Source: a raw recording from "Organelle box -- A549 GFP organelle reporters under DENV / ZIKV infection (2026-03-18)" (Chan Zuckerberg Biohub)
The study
Live A549 human lung adenocarcinoma cells, each well carrying one GFP-tagged organelle marker, were imaged in 3D every 6 hours on a spinning-disk confocal in four conditions: two uninfected replicate wells, one with Dengue virus and one with Zika virus. The collection lets organelle and cell appearance be compared across conditions.

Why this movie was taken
It is one field of an uninfected control well (A2), one of 16 uninfected fields with this marker, and was not chosen for what it shows. Left panel: GFP-tagged TOMM70, marking the mitochondrial outer membrane, as a maximum projection that may not span the cells' whole depth. Right panel: label-free phase of the same field, one plane, reconstructed from brightfield. Scale 0.353 µm per pixel. There are only 4 frames, at 0, 6, 12 and 18 h after the first; cells can move, divide or detach unseen between them. Fluorescence is shown at gamma 0.7 with fixed contrast, and the brightest parts can saturate. No correction for bleaching, drift or focus was added. There is no nuclear or membrane channel.

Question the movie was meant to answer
What do the mitochondrial marker and the cells look like over 18 h without virus, as a baseline for the infected wells?

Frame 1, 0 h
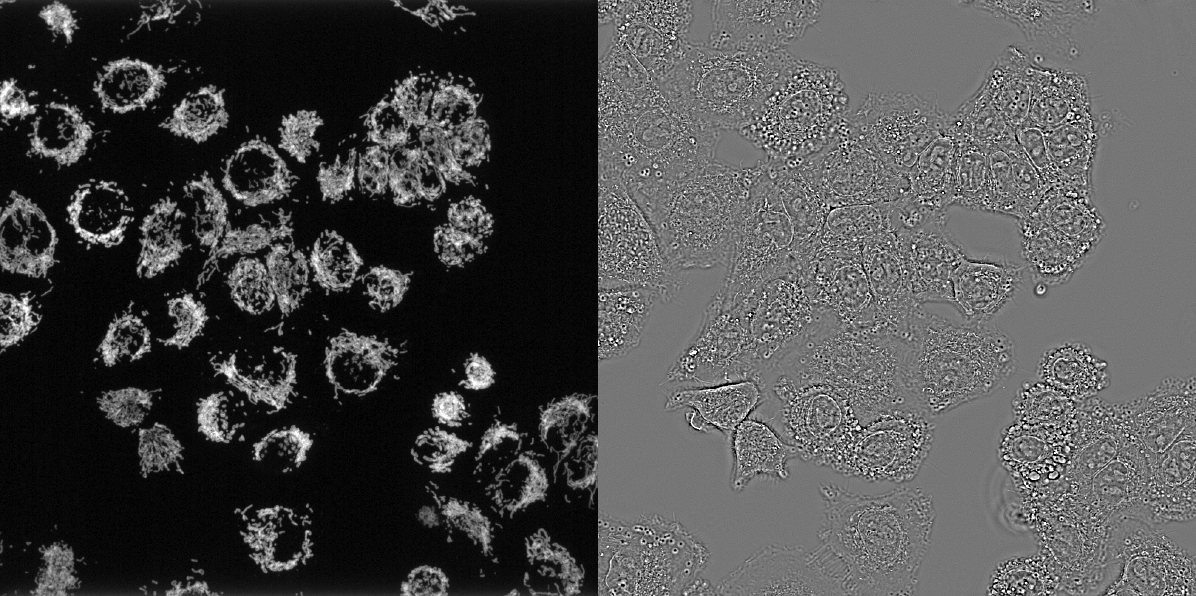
These A549 lung adenocarcinoma cells are spread in epithelial islands with open substrate still between them, and their mitochondria are gathered mainly around the nucleus. TOMM70 is an outer-membrane receptor that accepts chaperone-bound precursor proteins for import, so its GFP tag outlines the organelles but does not report membrane potential or respiration. From other work, mitochondria travel on microtubules, and the balance of fusion (mitofusins, OPA1) and fission (DRP1) sets their length. TOMM70 also links to MAVS antiviral signalling, and flaviviruses have been reported to either elongate or fragment mitochondria, so the infected wells need this uninfected range for comparison.

At 0 h most cells hold short rods and tubules packed into rings or one-sided crescents around a nucleus largely free of signal. Phase shows cytoplasm reaching well beyond them, with only scattered mitochondria in the thin periphery. The population is already mixed: some cells carry longer filaments, others shorter pieces, and several are crowded with refractile granules, perhaps lipid droplets or other vesicles. Two adjacent angular cells with sharp edges have dimmer, finely packed mitochondria; they may be recent daughters, though no division was seen. Most cells are well spread with visible nuclei and nucleoli, which fits a viable culture with room to grow.

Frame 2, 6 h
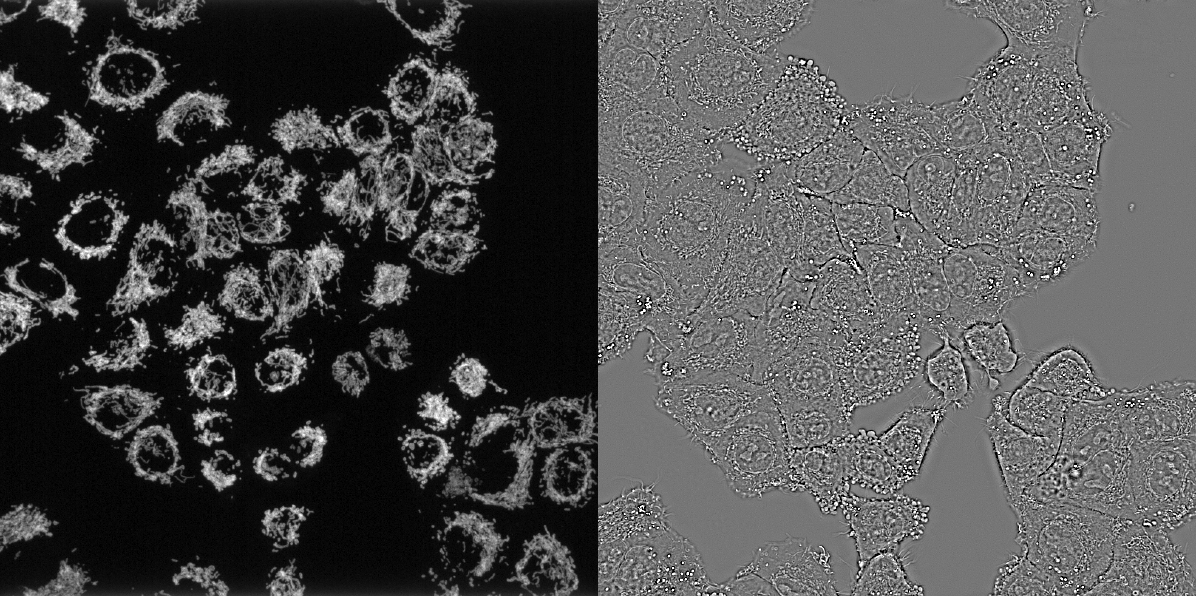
The epithelial islands are closing up: over six hours the cells have spread and shifted until the largest hole inside the main island, about 300 µm², and a sliver beside it are gone. A smaller hole next to a granule-filled cell has shrunk to a remnant, and the lower margin covers substrate that was bare. Migration, spreading and probably division all contribute, but six-hour spacing hides their shares. Division is suggested at the lower edge, where two granule-filled cells with one-sided mitochondria have been replaced by a group of four smaller ones of the same kind.

Where the two angular, dim cells sat, there are now flatter cells with brighter mitochondrial rings, while a similar small, dim pair, still trailing fine fibres, has appeared at the island's lower edge. The simplest reading is that the first pair re-spread and the second is newly divided, which would fit the daughter-cell guess; migration of the original pair is not excluded. In the neighbouring island, a vacuolated body with only hazy TOMM70 signal lies on or among healthy cells, perhaps a dying cell or its remains.

Mitochondria remain mostly perinuclear, but several crowded central cells now carry long, looping filaments around the nucleus, next to cells with short rods. That suggests the fusion–fission balance differs from cell to cell, though flattening can also make tubules easier to resolve. Both forms therefore belong to the uninfected baseline, so elongation alone would not indicate virus.

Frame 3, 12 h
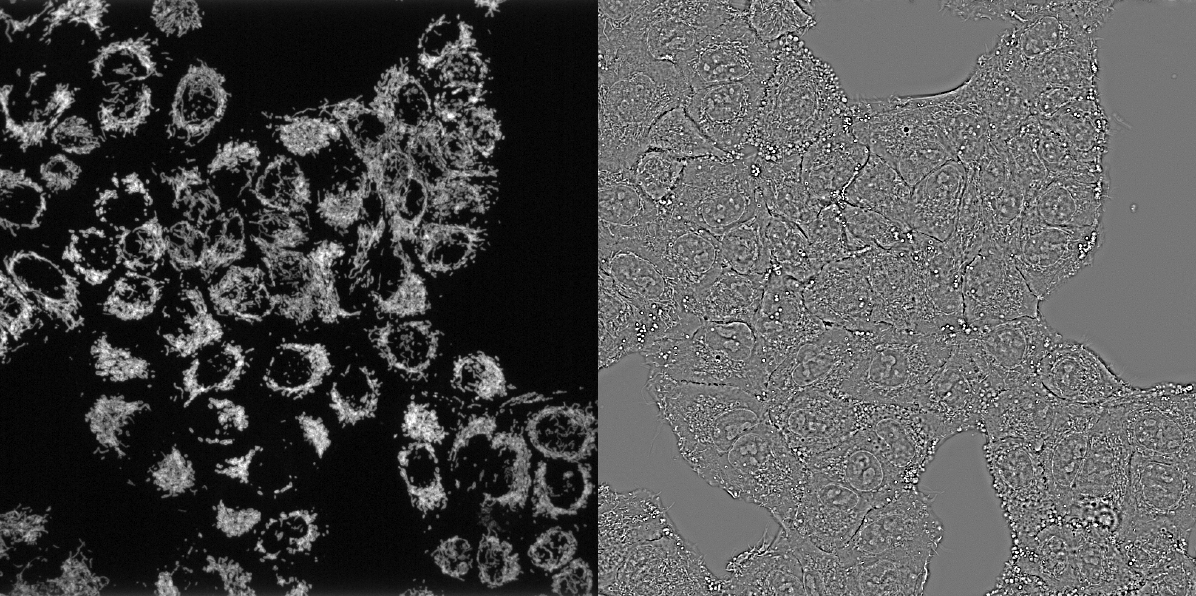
The two neighbouring epithelial islands have now joined: cells spread across the gap beside the small, dim pair, and the thin chain of cells at the lower margin has broadened into a flat sheet. The smooth, inward-curving edges left at the remaining gaps suggest tension along the cell margins, perhaps from actin cables, which are not labelled here.

The clearest sign of division so far is in the upper-left part of the island. Where one large cell held a closed mitochondrial ring, two nuclei now face each other across a straight boundary, each capped by half a ring: probably daughters that have already flattened. Below them is another small, angular pair, only slightly dimmer than its neighbours, while a dimmer, flatter pair has appeared in the lower right. Where the previous dim pair sat, there are flat cells with brighter rings and crescents. This recurrence strengthens the newly-divided-daughter reading, although no mitosis was caught and dimness varies between pairs.

In the lower sheet, mitochondria form compact caps beside the nucleus, with only a few short, bead-like pieces on its other side; long filaments persist in crowded cells above. Spreading may shape this distribution, but compact cells in the same area already held one-sided crescents at 0 and 6 h, so the arrangement may be retained or inherited. One-sided clustering and short mitochondria therefore also belong to the uninfected range and would not by themselves indicate infection.

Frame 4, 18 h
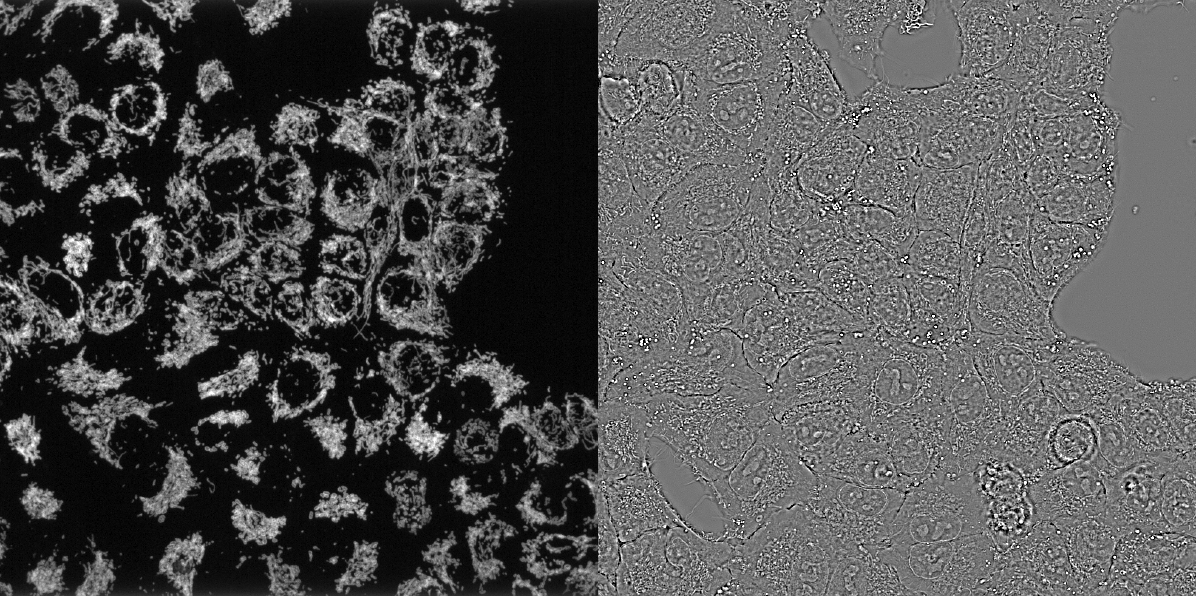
The joined islands have become an almost continuous epithelial sheet. Cells have filled the lower notch and most of the lower-left gap, leaving a lens-shaped hole of about 300 µm², and cells reaching into the upper gap have split it into smaller openings. Facing margins closed by roughly 7–9 µm on average, against about 3 µm for the large free margin. That free margin kept the pace of the previous six hours, so the facing margins sped up, or were joined by cells entering from outside the field.

The upper-left angular pair has been replaced by brighter mitochondrial rings and crescents, and a new rounded, dim pair sits just above. Near the lower margin, a refractile spherical cell holds dim, dispersed mitochondria around a clear centre, where a spindle and chromosomes would lie: probably a mitotic cell, though no chromosomes are labelled. Beside it, a granule-filled cell has two rounded lobes joined at a waist, with equally dim, short mitochondria spread through both. It is probably finishing cytokinesis; a dying, blebbing cell is the alternative. From other work, mitochondria are fragmented and dispersed in mitosis and refuse as division ends (PMC8595210).

In the lower sheet, several mitochondrial caps and one large ring persist, suggesting stable organisation. Among crowded cells, the long filaments present at 12 h are now drawn into a parallel bundle along a narrow, stretched cell, probably following microtubules aligned with its long axis. Baseline variation therefore includes crowding, probable division and perhaps some cell death.

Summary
These A549 cells form a growing epithelial layer. They spread, migrate and probably divide to cover bare substrate while keeping most mitochondria near the nucleus. TOMM70 marks the outer membrane, so it shows mitochondrial shape and placement, not respiration. From other work, microtubule transport and fusion–fission balance set that layout.

At 0 h the cells sit in separate islands, with mitochondria in perinuclear rings and crescents of mostly short rods and tubules. By 6 h, the largest hole inside the main island has closed, a smaller one is nearly shut, and some crowded cells show long, looping filaments. By 12 h, the two neighbouring islands have joined, flat lower cells carry compact one-sided caps, and one large ringed cell has been replaced by two facing nuclei with half-rings. By 18 h, the sheet is nearly continuous, and long mitochondria are bundled in a stretched cell among crowded neighbours. Bare substrate falls from about 30% to 11% of the field. Small cell pairs, mostly with dim mitochondria, appear at every time, in different places. With the rounded cell and the two-lobed cell at 18 h, they point to ongoing division, although no division was followed through.

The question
Partly answered. All four frames show the uninfected baseline to be mixed: perinuclear rings, crescents and caps (0–18 h), short rods beside long filaments (clearest from 6 h), small pairs (0–18 h), a probable mitotic cell and a cell probably in cytokinesis (18 h), and a vacuolated, perhaps dying body (6 and 12 h). The layer also becomes denser: TOMM70-positive area rises by about half, faster than the covered area, while signal per mitochondrion-bearing pixel stays nearly constant. The baseline therefore shifts with time, and infected wells should be matched for both time and density. No field-wide collapse or fragmentation of the network is apparent. One field, with no per-cell counts of each form, cannot give their normal frequency. Projection depth limits brightness comparisons (saturation is negligible), and no infected cells are shown here.

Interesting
1. Dim, finely packed mitochondria recur in small paired cells, and brighter rings or crescents later occupy those sites. The dim pairs carry roughly 70% of the typical cell's signal, as do the rounded and two-lobed cells at 18 h; one angular pair at 12 h is only slightly dim. Daughters may rebuild their networks after mitotic fission and dispersal within six hours. Moderately sure of the division link, less of the dimness, since taller cells may exceed the projected depth. Test: image a chromatin marker every few minutes, with full-depth stacks.

2. Mitochondrial form appears to follow cell geometry: caps in the flat lower sheet, long filaments in the crowded region, parallel bundles in the stretched cell at 18 h. Microtubule layout may guide placement. Low confidence, because compact granule-filled cells in the lower area already had one-sided mitochondria before the sheet formed, and flattening changes what is resolved. Test: grow cells on micropatterns with labelled tubulin, then depolymerise the microtubules.

3. In the last six hours, gaps between facing margins close by roughly 7–9 µm while the large free margin advances about 3 µm; from 6 to 12 h the two were similar. Some gap edges curve smoothly inward. Actin cables, crawling from facing sides or cells entering from outside the field could explain this. Moderately sure of the late difference, unsure of the mechanism. Test: image labelled actin and myosin during gap closure, with and without myosin II or Arp2/3 inhibitors.

